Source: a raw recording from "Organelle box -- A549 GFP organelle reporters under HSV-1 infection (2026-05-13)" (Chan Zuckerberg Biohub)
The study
Live A549 human lung adenocarcinoma cells, each well carrying one GFP-tagged organelle marker, were left uninfected or given mCherry-tagged herpes simplex virus 1 (HSV-1) at MOI 3 and imaged on a spinning-disk confocal, to record organelles, cell shape and nuclei over time.

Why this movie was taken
It is one of 8 uninfected control fields (well D2) for the MAP4 marker, to be compared with 16 infected fields (well C2) shown with the same layout and contrast. Four panels of one field: top left, GFP-MAP4 (marker for microtubules), a maximum projection that may not span the whole cell depth; top right, label-free phase, one plane; bottom left, the virus's mCherry channel, one plane (no virus was added to this well); bottom right, Hoechst (DNA), one plane. 0.352 µm per pixel. 8 frames, 3 h apart, 0 to 21 h after virus was added to the infected wells; no clock is described. Cells can move, divide or detach unseen between frames. Fluorescence is shown with gamma 0.7 and the brightest parts can saturate; bleaching, drift and focus are not corrected. Fields of one well may overlap and are not independent replicates. Nobody chose this field for what it shows; it may be uneventful.

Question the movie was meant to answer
Without virus, what happens, if anything, to the MAP4 pattern, cell shape, cell number, nuclei and mCherry-channel signal over 21 h?

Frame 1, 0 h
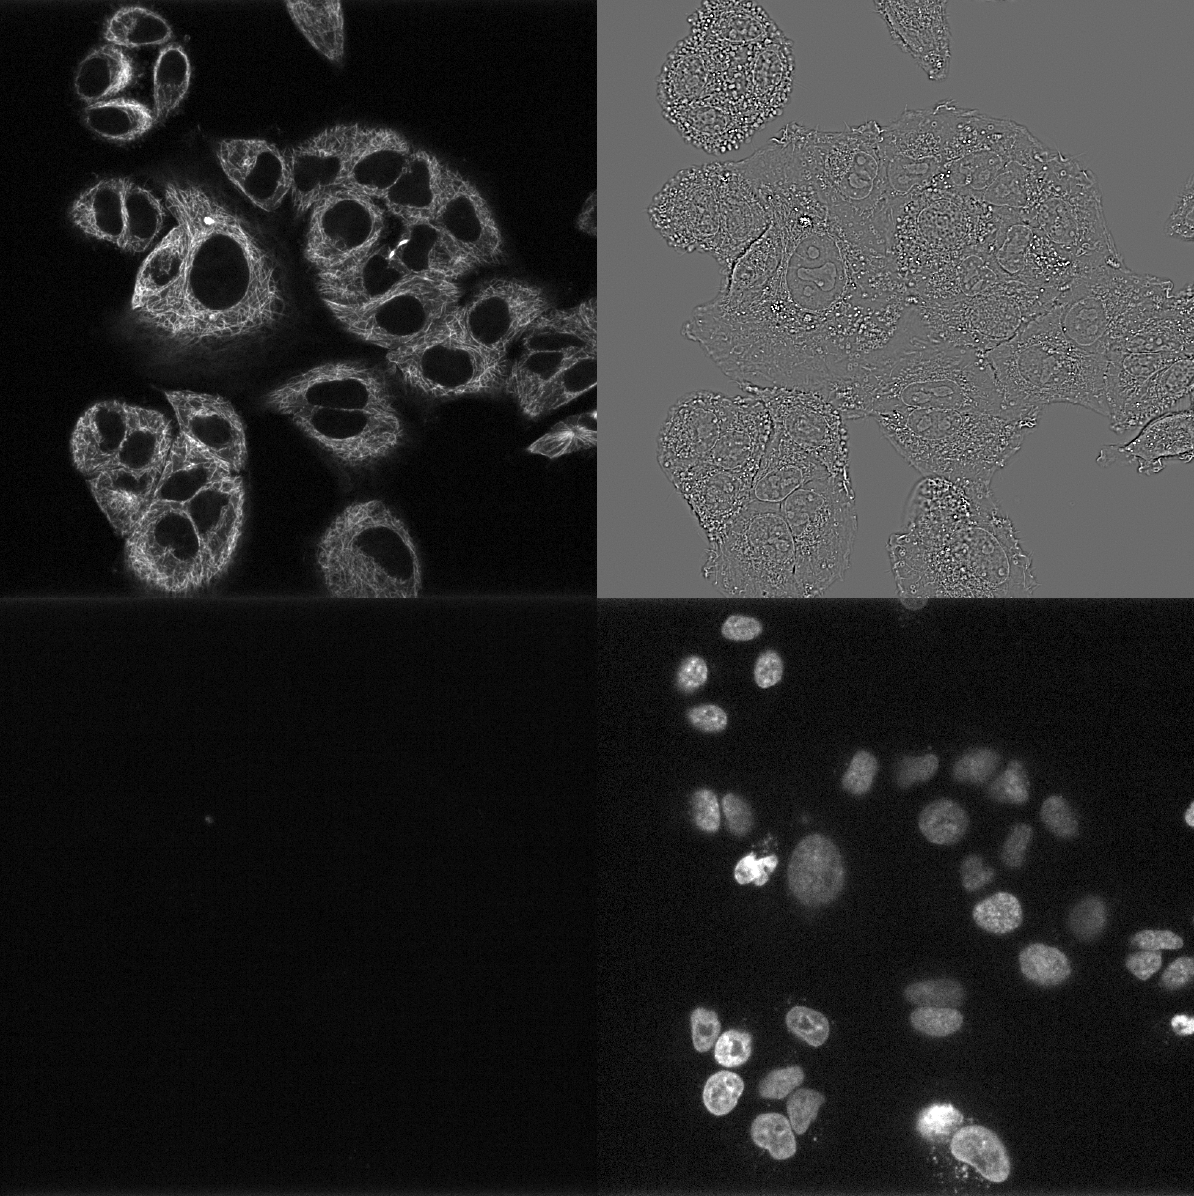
These A549 cells are lung epithelial tumour cells growing as cohesive islands, and their GFP-MAP4 marks the microtubules, the tracks for organelle transport and the material of the mitotic spindle. MAP4 binds along the microtubule lattice and, from other work, stabilises it. HSV-1 is known to ride microtubules to the nucleus, and its ICP0 protein later dismantles the network (PMC2882321), so this virus-free well shows what the network, nuclei and cell number do on their own.

At the start the interphase network is intact: fine, curving filaments fill the cytoplasm and wrap around nuclei that exclude MAP4. Phase shows thin, spread margins beyond the strongest MAP4 signal, especially around one very large cell whose oversized nucleus suggests polyploidy. The population is probably cycling, since a short, intense MAP4 rod lies between two small neighbouring nuclei, as expected of the midbody bridge of late cytokinesis.

Two nuclei stand out. Beside the large cell, one is bright and lobed, but its cell keeps an intact filament cage, so it may be misshapen rather than dying. Near the lower edge, a bright, fuzzy, out-of-focus DNA mass lies against a cell with its own smooth, intact nucleus and is probably a dying cell resting on it. Hoechst specks already lie beside both. The mCherry channel is essentially empty; its lone speck coincides with a MAP4-channel spot and a granular phase particle, suggesting autofluorescent debris.

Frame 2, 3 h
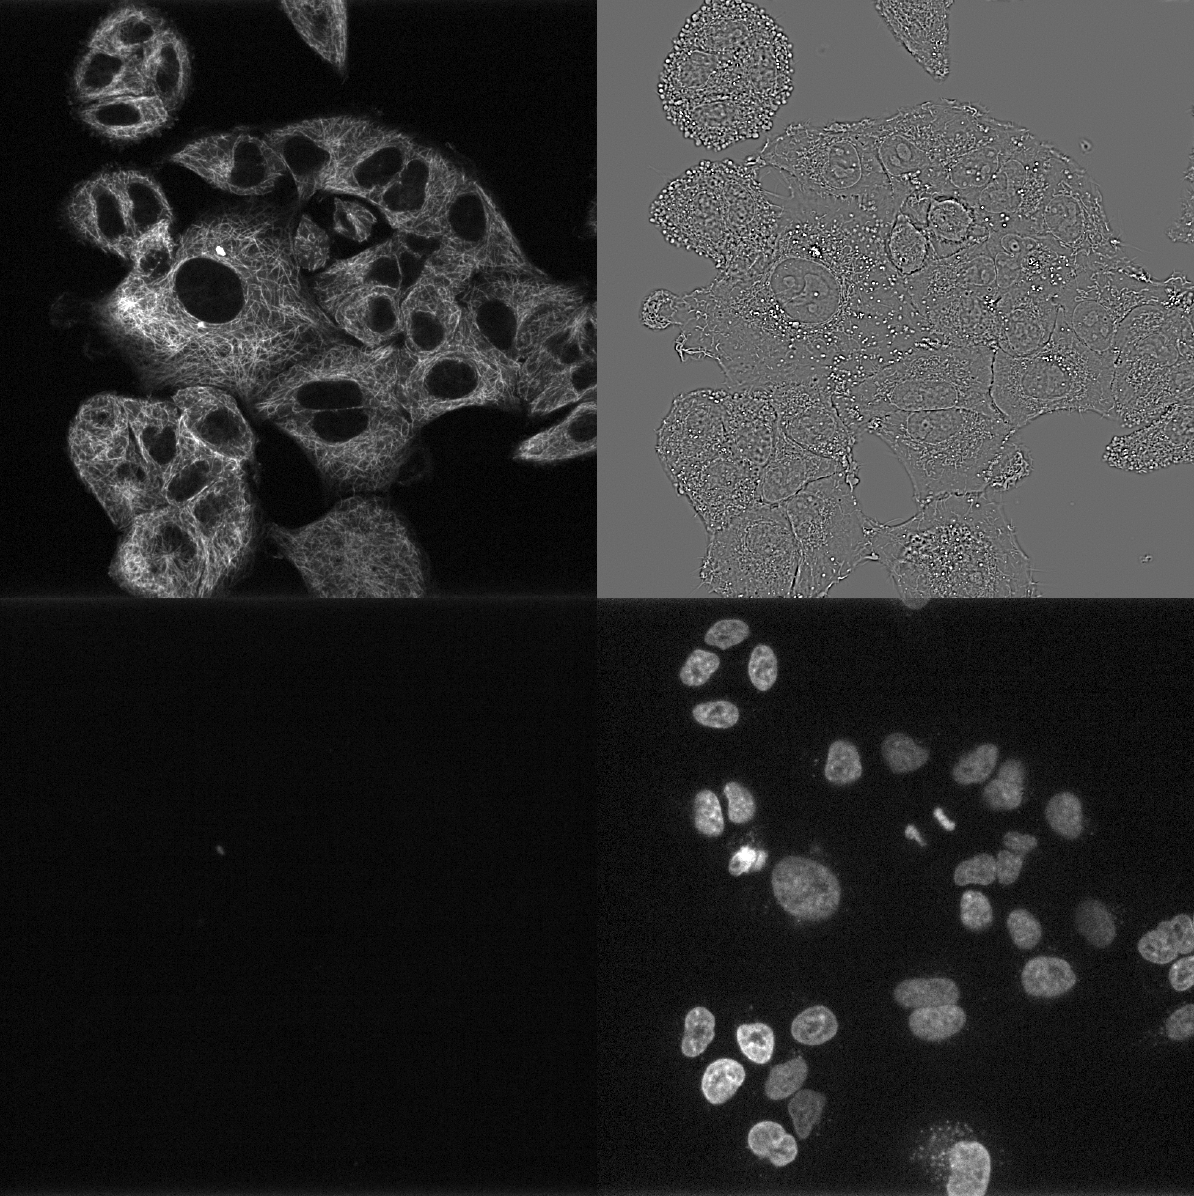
The uninfected cells keep proliferating: where a cell with a round interphase nucleus sat in the main island at 0 h, two small rounded cells now lie side by side. Each holds a compact bar of condensed DNA and coarse MAP4 bundles, placing the pair in telophase or very late anaphase. Just below, a single nucleus seems to have been replaced by two smaller ones in MAP4-ringed cells, probably another division. The midbody-like rod has gone, as expected if abscission finished.

Filaments now reach further across the large cell and fill its formerly dim margin. It may have spread, but its phase outline was already broad and the bottom cell's nuclear void is now covered by filaments, so a shift in sampled depth may contribute.

The lobed nucleus is slightly more compact, in a smaller cell that still has its filament cage, so its fate is open. The fuzzy DNA mass has gone, as if a dying cell had broken up or floated off; the bottom cell beneath keeps its smooth nucleus and mesh, with Hoechst specks still beside it. The mCherry channel remains essentially empty; its speck still coincides with the MAP4-channel spot.

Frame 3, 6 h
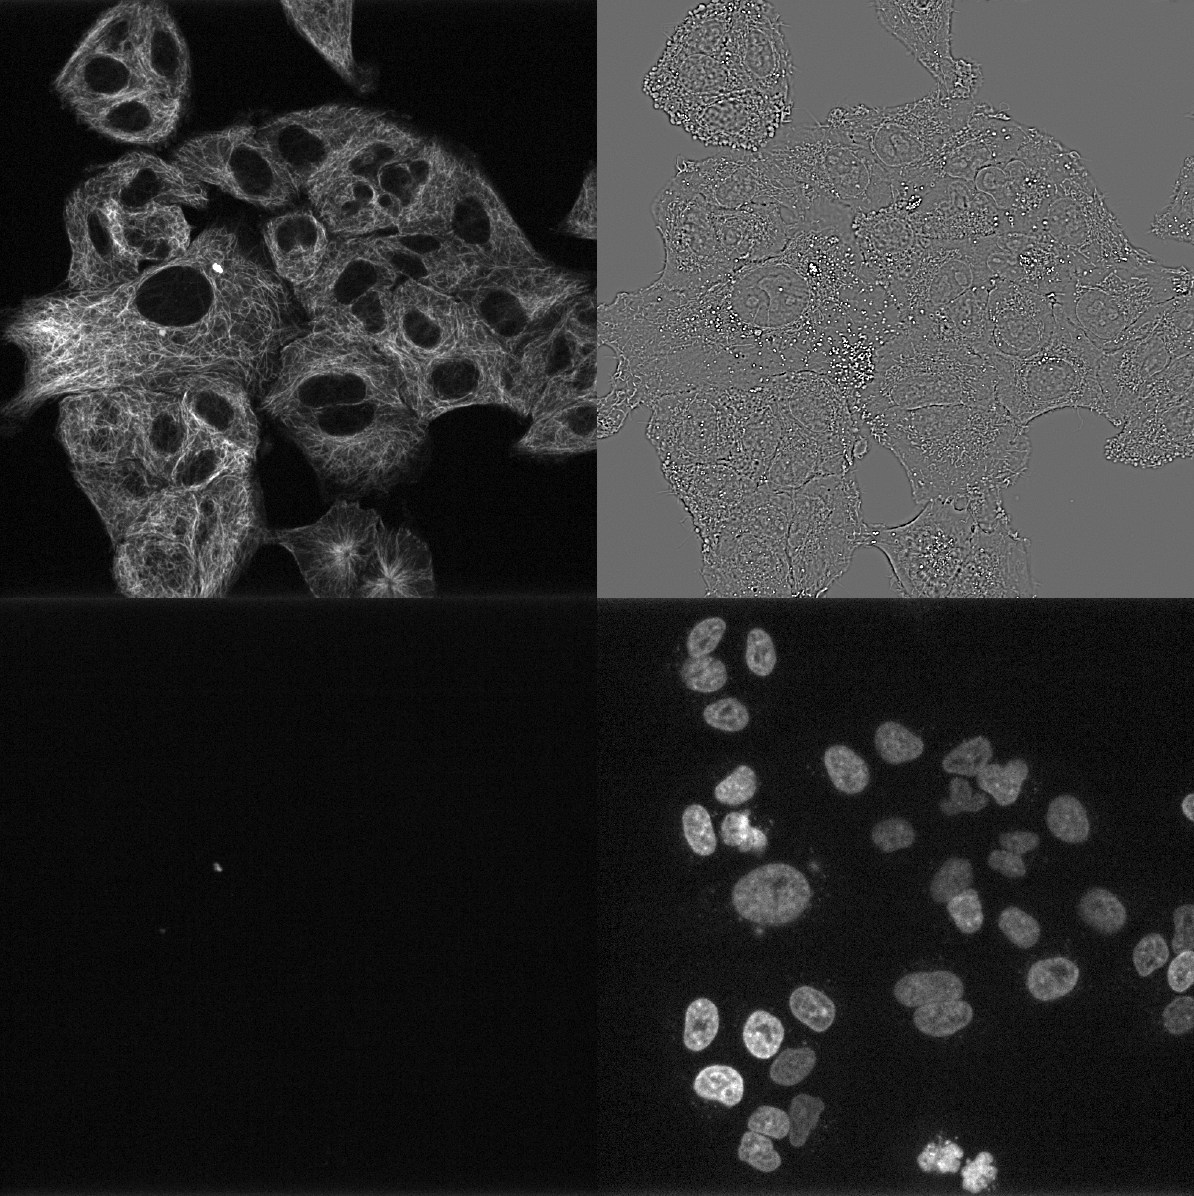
The cells go on dividing, and the pair in telophase at 3 h has returned to interphase: one daughter has spread into a larger cell with a decondensed nucleus and a filament cage. Its sister is probably the cell with a new, irregularly lobed nucleus near the upper island edge, perhaps after imperfect segregation.

The cell at the lower edge has swapped its even mesh for two radial MAP4 arrays, each centred on a bright, clumped DNA mass, with a dark cleft between them. This is late mitosis, probably telophase, in an unusually flat cell. The two masses derive from the smooth nucleus present at 3 h, and their Hoechst totals agree within a few percent, so the DNA seems evenly shared despite its ragged outline. The fuzzy mass of 0 h was a separate body, and this division says nothing about its fate. The cell with the bright lobed nucleus now has a broader filament cage, which argues against death.

The large cell's network and nucleus have shifted away from the island, consistent with spreading or migration. The mCherry channel shows only two specks, both matching MAP4-channel spots, so autofluorescence remains likely.

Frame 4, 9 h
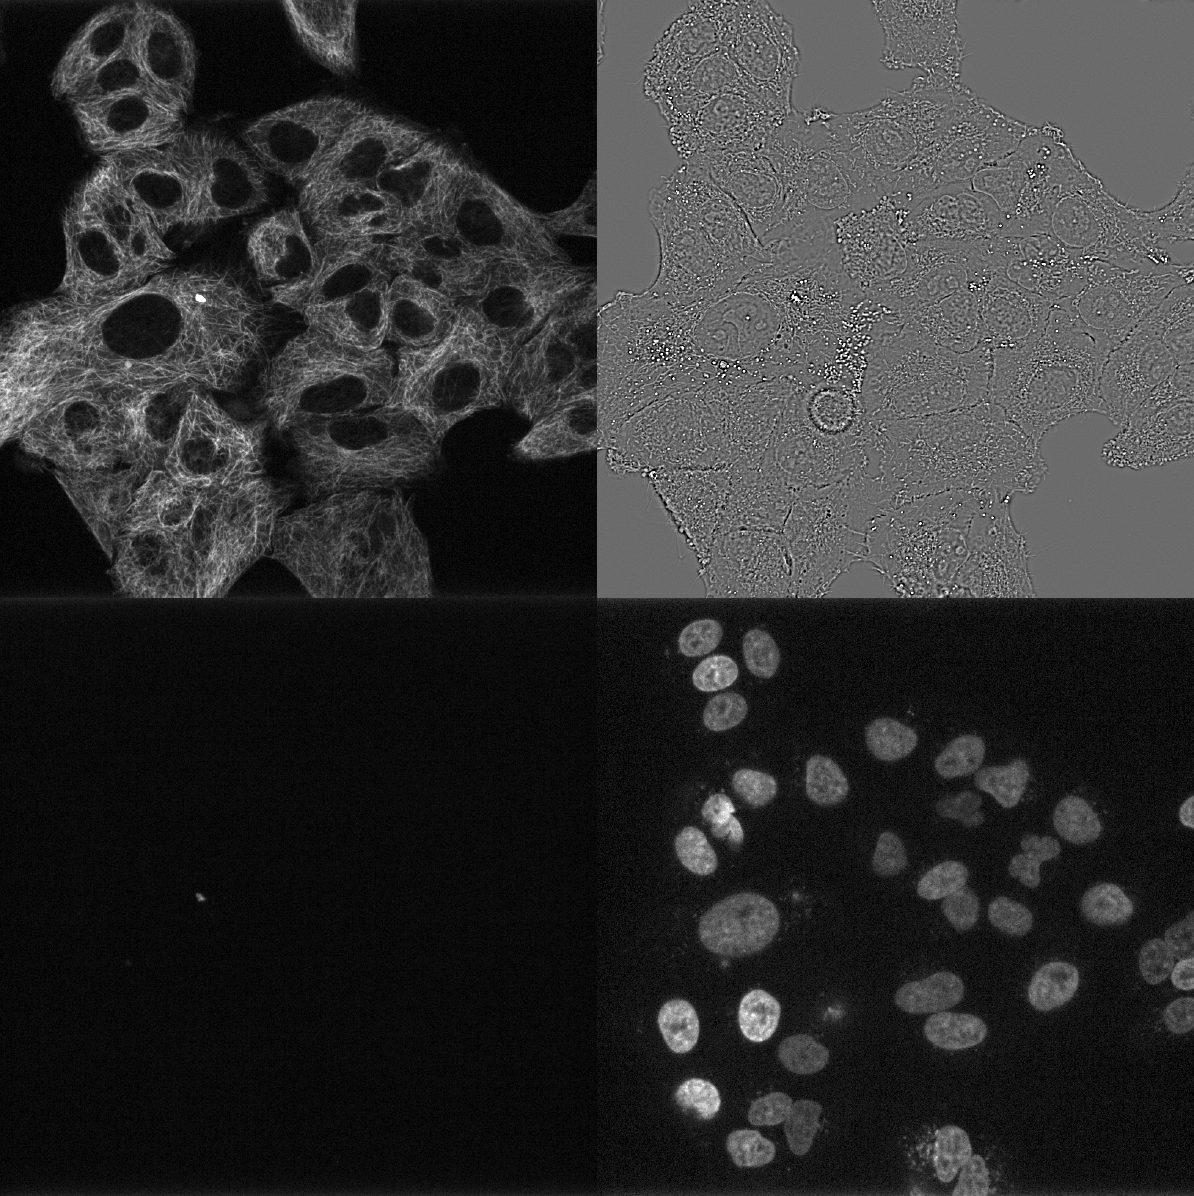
The cell at the lower edge has left mitosis: its two radial arrays have dissolved into an even MAP4 mesh, and two smooth, adjacent nuclei sit where the clumped DNA masses were. Nuclei have re-formed and microtubules are released from the poles. Whether cytokinesis finished is unclear. The MAP4 meshes overlap, yet phase shows a fine dark seam running from between the nuclei toward the upper margin, so these may be two daughters pressed together rather than one binucleate cell. Hoechst specks around them resemble those present at 0 and 3 h, before this mitosis, so missegregated chromatin is a poor explanation.

Below the large cell, one neighbour has lost its flat nucleus and filament cage. A rounded, refractile body now lies there with only hazy DNA and faint MAP4, so this cell has probably rounded up to die or divide above the imaged depth.

The large cell has moved further the same way, supporting migration. Its two mCherry-channel specks travelled along with it, so they are probably autofluorescent inclusions or attached particles rather than loose debris. No virus-like signal has appeared. The bright lobed nucleus now looks nearly split in two.

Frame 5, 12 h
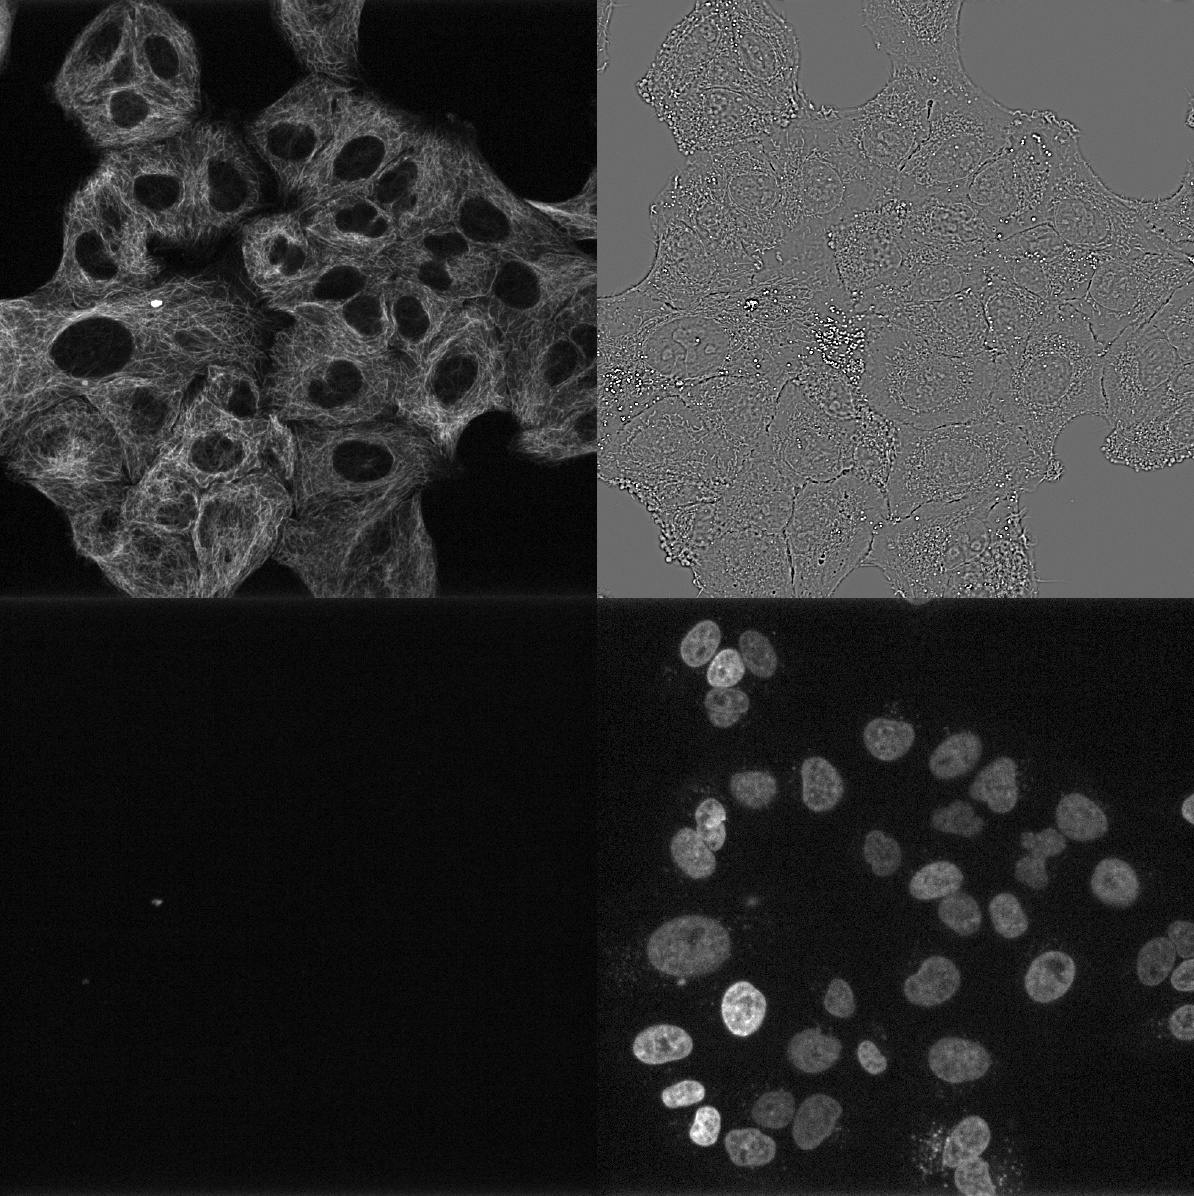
The island is still proliferating, with two divisions completing in this interval. The rounded, refractile cell below the large cell has been replaced by two small nuclei, one close to its former position and one roughly 24 µm further on, each in a small cell with its own MAP4 filaments. It therefore rounded up to divide, and the death I left open at 9 h is now unlikely. Near the lower free edge, one bright, coarsely textured nucleus has given way to two smaller, equally bright ones; that nucleus was perhaps already condensing its chromatin at 9 h. Both pairs are back in an interphase-like mesh. The second cell's passage from nuclear disassembly to re-formed nuclei fits between two frames.

In the pair at the bottom edge, the two nuclei stay pressed together under overlapping MAP4 filaments, while phase still shows a dark line between them. The frame does not decide between two tightly apposed daughters and one binucleate cell. The cell with the bright, bilobed nucleus keeps its filaments, arguing against imminent death.

The large cell continues in the same direction, carrying both mCherry-channel specks; no virus-like signal has appeared.

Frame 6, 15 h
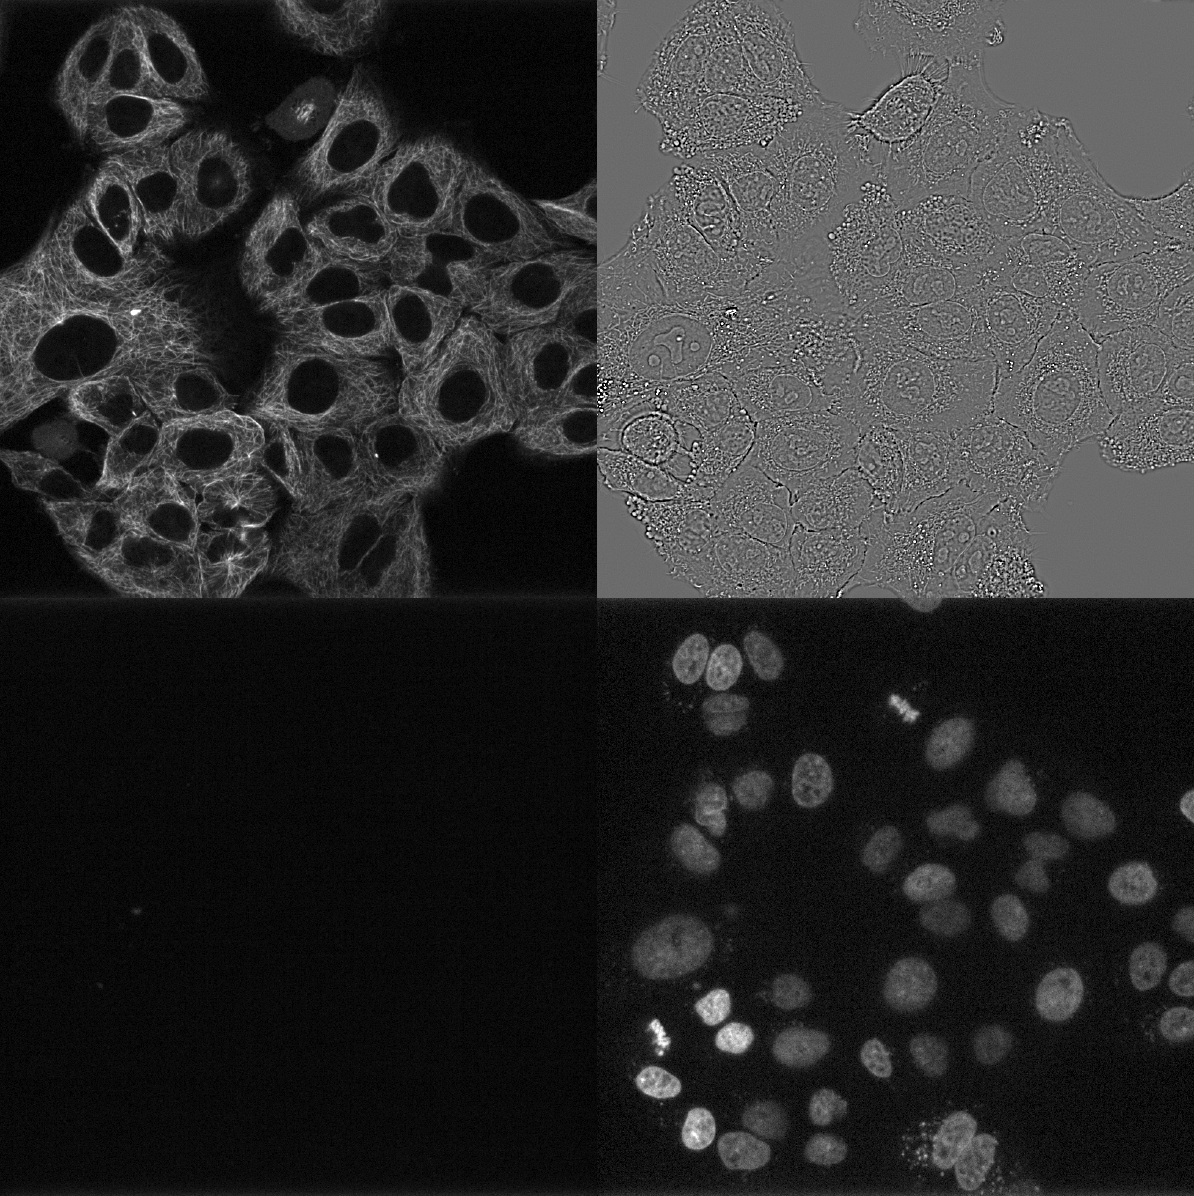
The uninfected island is in a burst of division. Two cells have reached metaphase, each a rounded, refractile body with a condensed chromosome plate. The one at the upper edge stays anchored by retraction fibres; its interphase mesh is gone, leaving a small MAP4 spindle in diffuse MAP4. The other, below the large cell, shows only MAP4 haze, probably because its spindle lies outside the sampled depth. From other work, phosphorylation detaches MAP4 from microtubules (PMC6743305), which probably helps the network turn over at mitosis.

Near the lower edge, two daughters are in late cytokinesis: a radial MAP4 array fills each, with intense bundles at their shared boundary. Elsewhere, two single nuclei have each become a smaller pair.

Nuclear voids now look cleaner across the field, more likely a depth shift than network remodelling. With the nuclei unobscured, the bottom pair shows two separate voids divided by a thin MAP4 band, as beside a cell border, so two apposed daughters are now at least as likely as one binucleate cell. No virus-like mCherry signal appears, but the smaller speck moved opposite to the large cell's nucleus, weakening my claim that the cell carries both.

